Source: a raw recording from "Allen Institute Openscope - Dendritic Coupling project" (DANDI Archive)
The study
Awake, head-fixed mice on a running wheel were habituated to Gabor-patch sequences and natural movies, whose patterns were violated in later sessions. Two depths of visual cortex were imaged at once to ask whether apical dendrite-soma coupling depends on how well visual input matches predictions.

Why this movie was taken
It is one of many recordings, not chosen for what it shows, and may be uneventful. Male mouse 644972 (Rbp4-Cre;Camk2a-tTA;Ai93, 162 days), primary visual cortex; layer 5 pyramidal neurons express GCaMP6f (brighter when calcium rises with activity). Left panel: nominal depth 14 µm, aimed at apical dendrites. Right: 276 µm, aimed at cell bodies. Bright cells can ghost at the same spot in the other panel. Two-photon, 9.5 Hz, motion-corrected and denoised by the authors; 3 raw frames averaged per frame (about 0.3 s), so fast events and single Gabor images are blurred. Contrast is fixed, set separately per panel. Clip 0-50.11 s, 160 frames; scale not recorded. Gabor sequences throughout ('fixed' block: four 0.3 s images, 0.3 s blank, every 1.5 s); pattern-violating sequences at 7.8-10.5 and 34.8-39.0 s. Recorded mean running speed is 0 throughout.

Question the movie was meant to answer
How does calcium activity in the dendritic and somatic planes behave during regular and pattern-violating sequences, and how are the two related?

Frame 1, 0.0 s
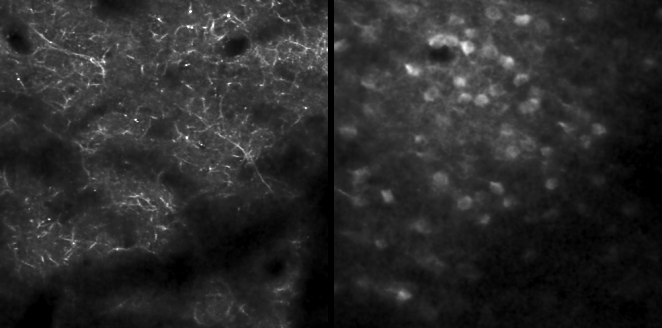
These are layer 5 pyramidal neurons of primary visual cortex, filmed at two levels of their vertical extent. Their somata integrate mainly basal and perisomatic input and drive the axon. Apical trunks climb to layer 1 and branch into tufts that, in other work, receive much feedback from higher areas. Back-propagating spikes and local dendritic calcium or NMDA spikes can link or separate the two compartments. GCaMP6f reports the resulting calcium, so the experiment can ask whether tuft and soma signals stay coupled when an expected Gabor sequence is broken.

In the tuft plane, thin branches and bright puncta, perhaps spines or branches crossing the plane, form patches of neuropil. Round dark gaps are probably vessels, and the broad dark bands may be shadows of surface vessels or places where the plane leaves labelled tissue. In the deeper plane, several dozen somata are visible, many with dim centres because GCaMP is largely kept out of the nucleus; a few curve around a dark vessel. That nominal depth is shallow for layer 5, and which tuft belongs to which soma cannot be traced here.

The mouse is stationary and viewing regular sequences. Brightness differs among cells, but one frame cannot separate activity from expression or focus, so this is a baseline.

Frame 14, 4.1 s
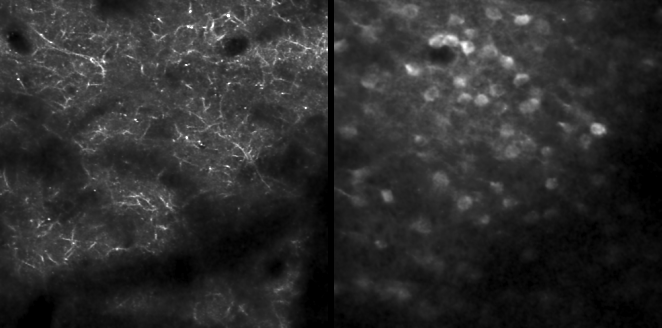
During these regular sequences the somata signal sparsely and at different times, with no population-wide surge. A cell along the oblique row beside the vessel brightens by 2.8 s and is back near baseline by 3.5 s. One bordering the vessel peaks at 3.2 s and has lost most of its signal by 4.1 s, just as a cell at the edge of the labelled group lights up with its nucleus still dim. Such brief rises probably reflect short spike bursts that open voltage-gated calcium channels, followed by calcium extrusion and GCaMP6f unbinding. A streak leading to the last cell also looks stronger, perhaps its proximal dendrite.

An isolated soma that was bright at the start fades over about two seconds, so part of its initial brightness was probably residual calcium.

The tufts show no comparably clear transient; branch brightness only wavers, which slight focus shifts could cause. Somatic activity without visible tuft signals need not mean decoupling, since these cells' tufts may lie outside the imaged plane.

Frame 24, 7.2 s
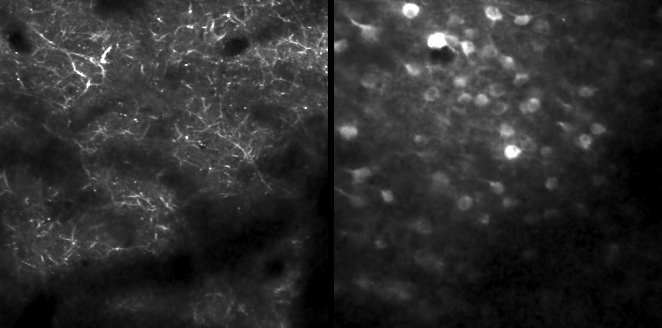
Several layer 5 neurons now fire strongly within the same brief window, the first clear grouped activity here. By 6.9 s a soma above the vessel, two near the upper margin and one in the lower cluster are bright, and at 7.2 s the mid-group soma beside that cluster cell becomes intense, while many neighbours stay flat. This suggests shared drive to a subset, probably bursts from visual input or an arousal change. Pattern violation cannot be the cause, since it starts at 7.8 s. Earlier, the edge cell decayed over about two seconds and another soma flashed at 6.0 s.

The tuft plane now gives clear transients too, in two steps. The forked end of the long dendrite brightens at 6.6-6.9 s, together with the lower-cluster soma, and both are fading at 7.2 s. Connected branch segments beside it then brighten sharply in the same frame as the mid-group soma. That selectivity argues against a focus shift, and the branching shapes against soma ghosts. Bursts invading the tuft, or dendritic spikes, in two neurons would fit. In a recording of this field made eight days earlier, the same branches and the same mid-group soma also rose together, so they are a good candidate pair, though no connection can be traced.

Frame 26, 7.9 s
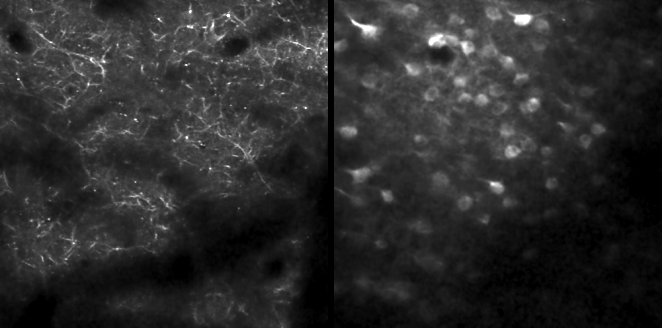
Activity passes to a different set of layer 5 neurons as the earlier group recovers. The mid-group soma stays bright at 7.6 s and then drops sharply by 7.9 s, while the cell above the vessel fades but remains raised, perhaps after a longer burst. A soma with an attached process brightens by 7.6 s, before the violating block begins at 7.8 s. Another near the same edge of the plane lights up only at 7.9 s, and a third, lower cell climbs gradually. The bright processes on the first two suggest that spike bursts raise calcium in the proximal dendrites as well as the soma.

The active tuft branches keep most of their signal at 7.6 s and are near baseline by 7.9 s. The mid-group soma follows almost the same course, rising, holding and dropping in the same frames, which strengthens the case that they belong together. No new branch replaces them, so the newly active somata have no visible tuft partner, probably because their tufts lie elsewhere or were not recruited. A violation response cannot be judged from this single frame at block onset.

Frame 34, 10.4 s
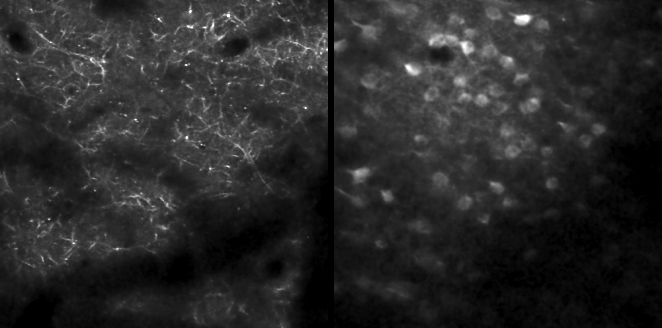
Layer 5 somatic activity stays high into the pattern-violating block, but as staggered peaks that continue the grouped firing begun almost a second before it; there is no new population-wide surge and many cells stay flat. The upper soma that lit up at 7.9 s is at the display ceiling from about 8.2 to 9.5 s, its proximal processes bright on both sides at first, and is still well raised at 10.4 s, so it probably went on spiking rather than firing one burst. The cell beside the vessel rises sharply at 9.1 s. The lower cell with attached processes dips, then climbs again from 8.8 s to a peak at 9.5 s, when a neighbour of the upper soma also brightens briefly. All are declining by 10.1 s, as calcium is cleared and GCaMP6f unbinds.

A cluster of tuft branches brightens at 8.2 s, as the upper soma reaches its maximum, and fades over the next second. Its branched form and offset position argue against a ghost, whereas a patch brightening at 8.5 s directly over the upper soma probably is one. A back-propagating burst could link the branches to that soma, but a shared parent neuron is unproven. The later somatic peaks lack a clear tuft counterpart. Because the activity was already high before the block, these events cannot be assigned to violation.

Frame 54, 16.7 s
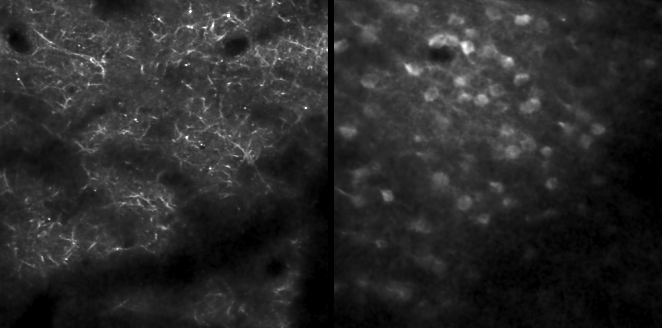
With the regular Gabor sequences back from 10.5 s, the layer 5 somata quieten but do not fall silent, mostly signalling one at a time. The lower cell with attached processes loses most of its raised signal by 11.3 s. The upper soma that fired through the violating block is still high then and settles lower by 12.6 s, so its calcium is being cleared slowly after prolonged spiking.

A rounded cell brightens at 11.0 s around a dim nucleus and is near baseline by 12.6 s. By then a cell at the plane's border is lighting up along with its attached process, and the one beside the vessel has risen again, probably from a second burst. The border cell fades quickly, the vessel cell over several seconds. After 13.6 s somatic activity is low, apart from modest rises at 16.1-16.4 s in the mid-group soma and a few others.

Tuft events are weak: separate short branches brighten together at 14.2 s, and one short segment brightens at 15.8-16.1 s. The first has no somatic counterpart in view. The second overlaps the small somatic group, but no pair can be named. The quieter spell may reflect lower drive or chance, and one block cannot tie it to restored predictability.

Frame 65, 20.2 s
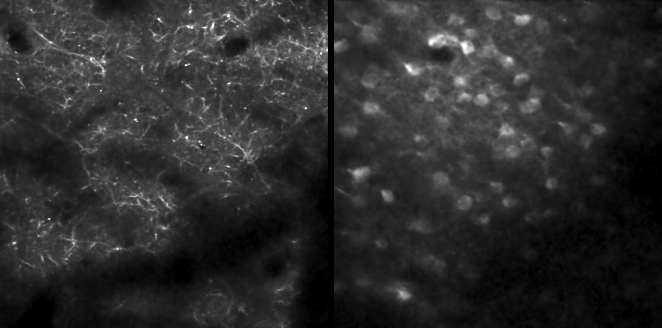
Layer 5 firing picks up again while the Gabor sequences stay regular, so the quiet spell was temporary and stronger activity needs no violation. A soma low in the plane brightens by 17.3 s, dims by 18.9 s and brightens again at 20.2 s, probably two separate bursts. Its neighbour and a cell at the border of the labelled group peak around 18.0-18.3 s and subside over the next second. A cell with attached processes rises in steps from 19.2 to 20.2 s. The lower-cluster soma peaks at 19.9 s, and at 20.2 s several scattered somata, including one bordering the vessel, are also raised. This loose grouping suggests partly shared drive, although many neighbours stay flat.

In the tuft plane, a branching dendrite and nearby short segments brighten at 19.2 s and have lost most of their signal by 19.9 s. No active soma lies beneath them, which argues against a ghost. The processed cell begins rising in the same frame but lies far to the side, so a burst in an unseen parent soma is at least as plausible. In earlier work on these neurons, nearly all tuft events were accompanied by a somatic one (PMC6974354), so a purely local dendritic spike is less likely. The lower-cluster soma now rises without the forked dendrite end that accompanied it at 6.6-6.9 s.

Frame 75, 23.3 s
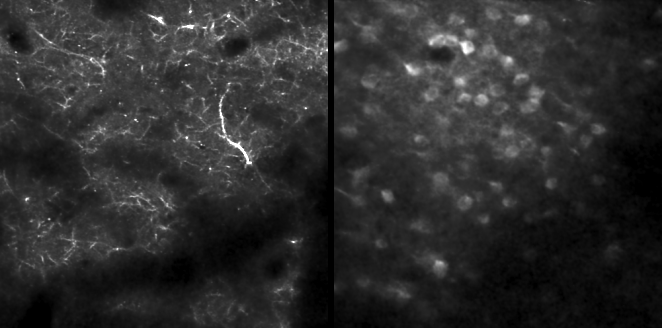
A tuft dendrite now produces the strongest calcium event so far, during regular Gabor sequences. One long branch is dim at 22.7 s and intensely bright by 23.3 s, from a junction where several branches converge, perhaps where apical trunks enter the plane. Its neighbours at that junction stay dim, and the branch that lit there at 19.2 s did so without this one. Sibling tuft branches of one layer 5 neuron in V1 usually signal together, with branch-specific events rare and small (PMC6974354), so dendrites of different neurons probably meet here. A dendritic calcium spike or a back-propagating burst could produce so large a rise; a branch-specific NMDA spike is possible but less likely. Separate segments farther off brighten too, perhaps parts of the same arbor or co-active cells.

The somata had been recovering. The low cell peaks near 20.5 s and is much dimmer by 22.4 s, and the cell with attached processes loses its signal over about two seconds. At 23.3 s a different lower soma lights up alongside the tuft event, and the soma at the far end of the oblique row rises modestly. Their offset positions argue against ghosts. Both are candidate partners, but no connection is visible.

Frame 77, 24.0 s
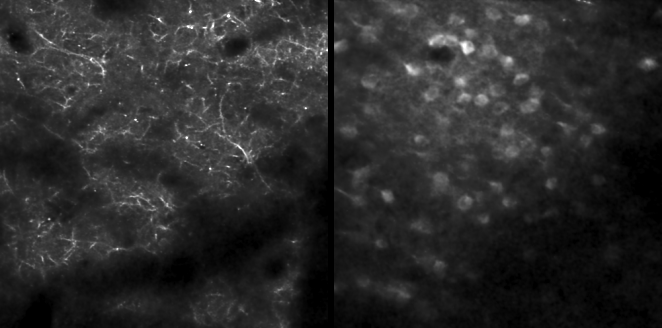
The strong tuft event is ending, as its dendrite clears calcium quickly after what was probably a brief dendritic spike or back-propagating burst. The long branch is still bright at 23.6 s but only modestly raised at 24.0 s. Its thin distal part dims first, while the thicker stretch near the junction keeps signal longer. Thin branches have more membrane per volume and so usually extrude calcium faster, although the thick part also began brighter. Several separate segments that rose with it fade too, consistent with one arbor or co-active cells.

The lower soma fades alongside, nearly to baseline by 24.0 s. The parallel rise and fall slightly strengthens it as a candidate partner, but shared input to two neurons would look the same.

Activity then moves on: a previously dim soma at the far side of the plane lights up at 24.0 s, as other fine tuft branches near the upper margin brighten. Streaks at the matching margin of the somatic plane are probably their ghost. Regular sequences continue, so no violation explains this.

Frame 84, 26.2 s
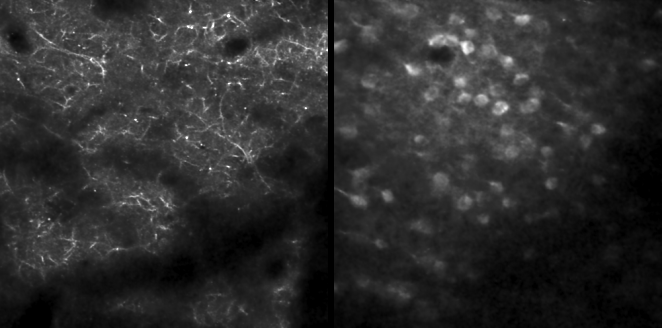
Layer 5 firing stays sparse and passes from cell to cell while the Gabor sequences remain regular. The soma at the far side holds its signal at 24.3 s and is close to baseline by about 25.2 s, as expected for one brief burst. A soma at the upper margin flashes at 24.9-25.2 s. A cell at the end of a row of steadily lit neighbours then rises from a faint ring at 25.5 s to clearly bright by 26.2 s. This stepwise climb suggests continued spiking, and the flat neighbours argue against a focus shift. A border cell and its attached process light up over the same two frames, probably as a burst raises calcium in both.

Tuft signals are small and brief. One short branch cluster peaks at 24.6 s. The thick dendrite near the junction, which had almost recovered from the large event, brightens again at 24.9 s and fades by 25.5 s, so it was reactivated rather than simply clearing calcium. This coincides with the upper-margin flash, but the two lie far apart, so timing is weak evidence of a link. At 25.8-26.2 s a few separate short segments brighten modestly, in step with the row-end and border cells; either could be their parent, or neither.

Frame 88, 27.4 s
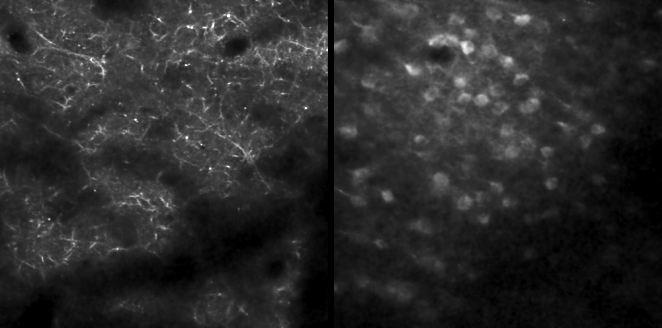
Layer 5 activity hands over again to new cells during regular Gabor sequences, while a tuft branch fires briefly. The soma at the end of the row stops climbing after 26.2 s and nears baseline by about 27.1 s. The border cell with its attached process also fades, its soma losing most of its signal by 26.8 s, as expected once spiking stops. A neighbouring border cell rises modestly at 26.5 s. At 26.8 s another soma higher along the border and a rounded cell in the middle, perhaps overlapping a second one, brighten together, then decline by 27.4 s. With most neighbours flat, this suggests a small co-active subset.

In the tuft plane, a short branch starts to brighten at 26.5 s, peaks sharply at 26.8 s with a second segment nearby, and is near baseline by 27.1 s. Its onset precedes the 26.8 s somatic pair but coincides with the modest border-cell rise, so a local dendritic spike or a back-propagating burst remains possible. Neither parentage nor direction can be established.

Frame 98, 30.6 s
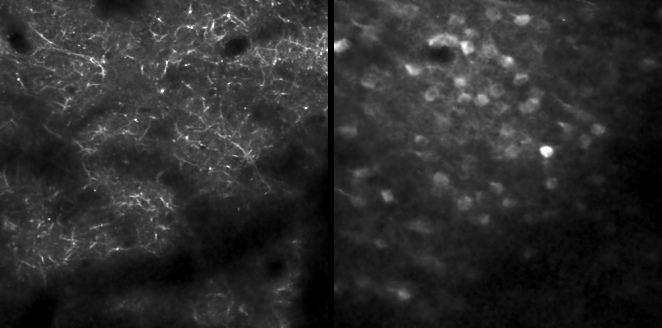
Layer 5 firing is at its sparsest for several seconds, then a few cells signal together, all during regular Gabor sequences. A soma at the lower margin starts to brighten at 28.4 s, peaks at 28.7 s and then declines, though it is still slightly raised at 30.6 s. The fast rise and slower fall fit one short spike burst followed by calcium clearance, and no tuft branch clearly brightens with it.

By 30.6 s a soma that was dim at 29.9 s has become the brightest in the plane, while its near neighbours stay flat, so this is probably a strong burst in that cell rather than a focus change. A soma at the opposite edge of the labelled group brightens too.

In the tuft plane, short branches and a nearby punctum light up at 30.6 s. No active soma lies beneath them, which argues against a ghost. The brightest soma was already about half-way up at 30.3 s, when these branches had barely risen, so a back-propagating burst from it would fit. A dendritic spike in another cell is not excluded, and timing alone cannot assign a parent.

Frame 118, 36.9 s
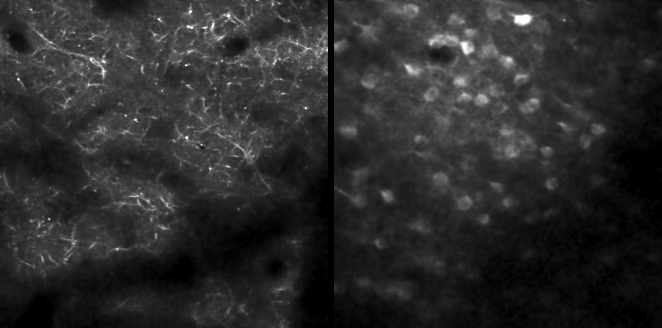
Layer 5 activity passes between small groups as the second pattern-violating block begins at 34.8 s. The bright soma from 30.6 s still holds part of its signal at 31.5 s, when a cell with attached processes lights up, probably from a burst that also raises calcium in its proximal dendrites. Two other somata flash at 32.1 s.

At 32.8-33.1 s, still during regular sequences, short tuft branches converging on a junction become intensely bright, with separate segments farther out, and are near baseline by 33.7 s. The thin branch between them stays dim, so these may be co-active dendrites or parts of one arbor leaving the plane. No soma shows a comparable rise in the same frames, so the parent is probably out of view.

A soma at the upper margin flashes from 33.4 s, before the violation, and stays raised with further peaks to 36.9 s, probably from repeated bursts. Half a second into the block, at 35.3-35.6 s, a bright spot at the junction and several short segments light up strongly, while the border cell with its long process rises in the same frame. By 35.9 s these tufts are nearly back to baseline, and three somata along one side brighten together and then subside without their own tuft transient. Shared drive is plausible. Since grouped somatic firing at 6.6-7.2 s and stronger tuft events preceded any violation, a violation response is not established.

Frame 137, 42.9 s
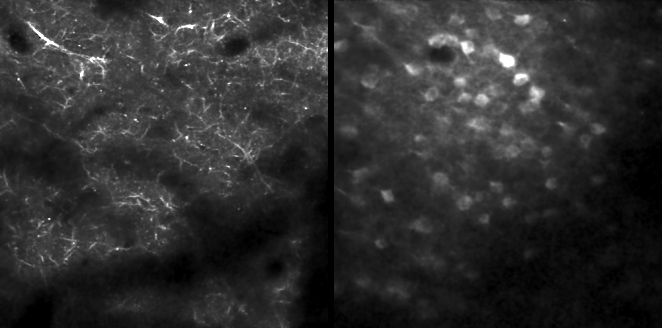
Layer 5 somata stay fairly quiet through the rest of the violating block, but a tuft dendrite does not: at 37.2 s a branch beside the end of the long dendrite brightens clearly and fades by 37.8 s. The mid-group soma that accompanied neighbouring branches at 7.2 s rises weakly in the same frame, as expected if they share a neuron. The upper-margin soma loses most of its calcium by 38.4 s and is raised again at 41.0 s, after regular sequences have returned at 39.0 s, with no comparable somatic rise elsewhere before 41.9 s.

By 42.9 s three adjoining somata in the oblique row beyond the vessel are bright, one far more than the others, and a blurred cell in the middle of the group also rises. Most neighbours stay flat, so shared drive to a subset, producing bursts, is likely.

In the tuft plane, a long, thick dendrite and its side branch become intensely bright, as do the upper-margin segments that also lit at 23.3 s. Much of the tuft signal is already present at 42.5 s, when the somata have barely risen. Dendritic spikes could lead, but thin dendrites can also report calcium sooner than a large soma, and the lead is at most one 0.3 s frame. The far-end soma of the row had risen with the same segments at 23.3 s, making it a repeated candidate partner. Violation is not required for such a joint event.

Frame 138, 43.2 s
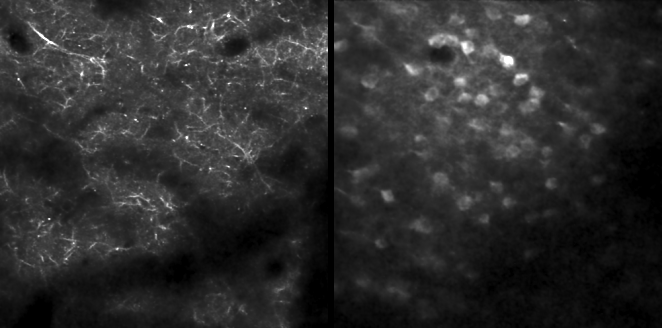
The joint event is already subsiding in both compartments, which fits brief bursts followed by calcium clearance rather than sustained firing. The three co-active somata recover unevenly. The brightest is still intense but its bright area has shrunk, and since it saturates the display its true fall may be larger. The middle one loses almost half of its signal and the one at the far end of the row slightly more than half, while the blurred mid-group cell keeps more. These differences probably reflect burst size or timing, with perhaps a little continued spiking in the brightest cell.

In the tuft plane, the far end of the long dendrite drops most, the side branch loses about half, and the thick stretch stays raised. This resembles the fading at 24.0 s and fits faster extrusion from thin branches. The separate segments near the upper margin also dim, one sharply. The shared decline keeps these somata as candidate partners, but co-active, unrelated neurons would look the same.

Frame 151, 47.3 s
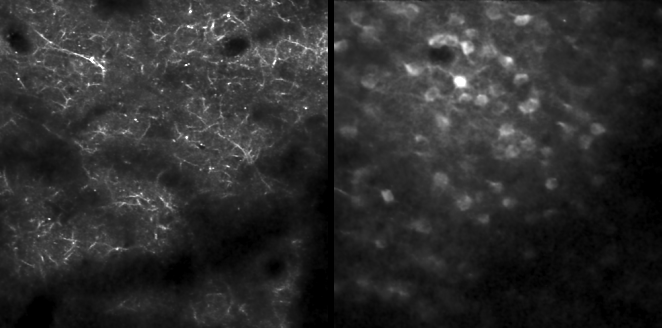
One layer 5 neuron now fires strongly as a tuft dendrite lights up again, with regular Gabor sequences still running. The earlier joint event clears first: the brightest soma of the oblique row loses most of its excess signal by 44.4 s and its neighbours stay low. A soma just below the vessel then starts to brighten at 46.6 s, peaks at 47.0 s and is still intense at 47.3 s. Its proximal processes become easier to see, so the burst probably raises calcium there too. A blurred cell below it and one in the lower cluster rise modestly at 47.3 s.

In the tuft plane, the long dendrite had faded, but by 47.3 s its forked end is bright while the stretch that dominated at 43.2 s stays weaker. The forked end was also active without that stretch at 6.6-6.9 s, so two overlapping dendrites are more likely than one arbor recruited in parts. Another branch farther away brightens too. The soma below the vessel is already at its peak before any tuft signal appears. The lower-cluster soma starts in the same frame as the forked end, as it did at 6.6 s, and is therefore the better candidate partner; whether spikes or a dendritic event came first cannot be resolved at this speed.

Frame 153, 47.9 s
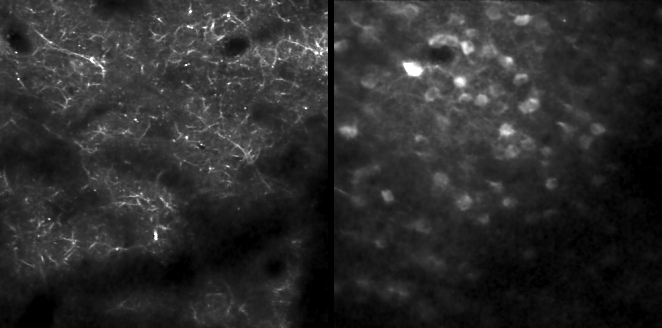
Strong firing moves quickly through several layer 5 neurons during regular Gabor sequences. The soma just below the vessel is already dimming by 47.6 s as a cell in the lower cluster peaks and another beside the vessel begins to rise. By 47.9 s the cluster cell has lost much of its signal, while the vessel-side cell saturates the display, its two-step rise suggesting continued bursting. A soma at the plane's margin brightens as well. Most neighbours stay flat, so a subset is probably recruited in close succession.

In the tuft plane, the end of the long dendrite brightens further at 47.6 s and fades by 47.9 s. It rises and peaks in the same frames as the cluster cell, as it did at 6.6-6.9 s, which makes that cell its best candidate partner and weakens the case for the soma below the vessel. The cluster cell also fired at 19.9 s without this dendrite, a one-sided relation like that reported for these neurons, where many somatic events fade before the tuft (PMC6974354). The dendrite fades as the vessel-side soma surges almost beneath it, arguing against a ghost. A separate short segment lights up at 47.6 s and is brighter at 47.9 s, perhaps input from an unseen parent.

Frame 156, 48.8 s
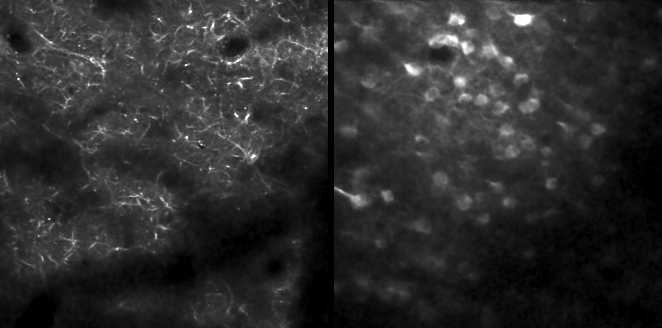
Layer 5 firing passes to another set of neurons during regular Gabor sequences, and a tuft group then joins in. The vessel-side cell, the margin soma and the cluster cell are clearing calcium, the first still raised at 48.8 s. At 48.5 s the border cell lights up with its long process, which is brighter than its soma. A burst probably raised calcium in both; a thin process can show a larger rise because it has little volume per membrane area. The somata curving over the vessel and one above them brighten together, suggesting shared drive. By 48.8 s the upper-margin soma surges to saturation and a blurred cell beyond the vessel rises.

The earlier short tuft segment fades by 48.5 s. At 48.8 s separate short segments and a spot at the branch junction brighten together. No comparably active soma lies beneath them, arguing against ghosts. These are not new partners: the junction spot and the pair next to it lit together at 35.3 s, and the upper segments at 26.2 s, so they are either parts of one arbor recruited in different combinations or dendrites of two neurons. The border cell rose on all three occasions and the upper-margin soma only on the last two, having flashed several times without them. The border cell therefore fits better by timing, but it lies across the plane and also fired at 12.9 s without these segments, so parentage stays open.

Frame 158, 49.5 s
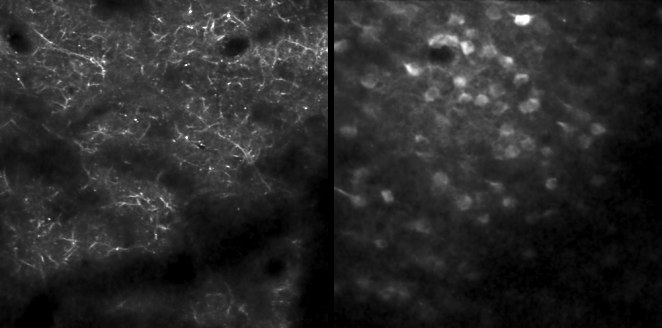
Layer 5 activity is subsiding in both compartments, with no clear new somatic or tuft onset, so this is mainly calcium clearance after the grouped bursts. The tuft segments lit at 48.8 s dim within 0.3 s and are close to baseline by 49.5 s. The pair between the junction and the upper segments falls first, while the junction's bright spot and the upper segments keep some signal at 49.2 s. Their roughly shared decline fits one arbor or co-active dendrites.

The somata recover unevenly. The cell above the vessel and the cell with the long process lose most of their excess signal, while the vessel-side cell declines more slowly. The upper-margin soma stays near saturation, so its true fall is hidden and it may still be spiking. Its outlasting the tuft signal does not rule it out as a partner, because somata usually clear calcium more slowly than thin branches.

Regular sequences continue, and across the clip strong joint events occurred without violation, so no violation-specific change in coupling can be established here.

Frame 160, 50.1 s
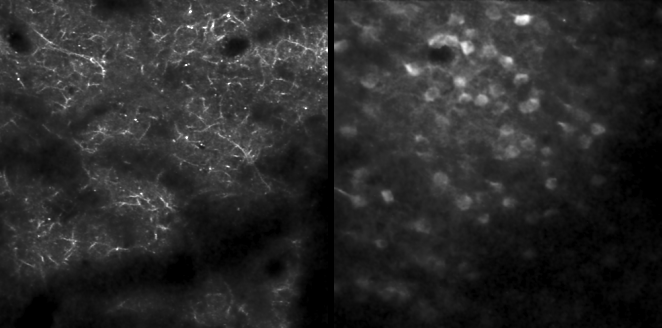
The clip ends with layer 5 still clearing calcium: no soma or tuft branch shows a clear new transient, while regular Gabor sequences continue. The upper-margin soma, near saturation at 49.5 s, dims by 49.8 s and again by 50.1 s, though it remains the brightest cell in the plane. That visible fall makes continued strong spiking, raised as a possibility earlier, less likely and fits the tail of a large burst, with slow calcium extrusion from a big cell body. The vessel-side cell falls only a little further towards its resting level, and the somata curving over the vessel stay nearly steady, so much of their remaining brightness may be resting signal or expression.

The tuft branches stay near baseline while the upper-margin soma is still raised. This mismatch probably reflects different clearance rates as much as any loss of coupling, so onset timing is a better guide than decay. Over the clip, a few dendrites lit up more than once with the same soma, which narrows the candidates, but without traced arbors and many more events even repeated timing cannot prove that the two belong to one neuron.

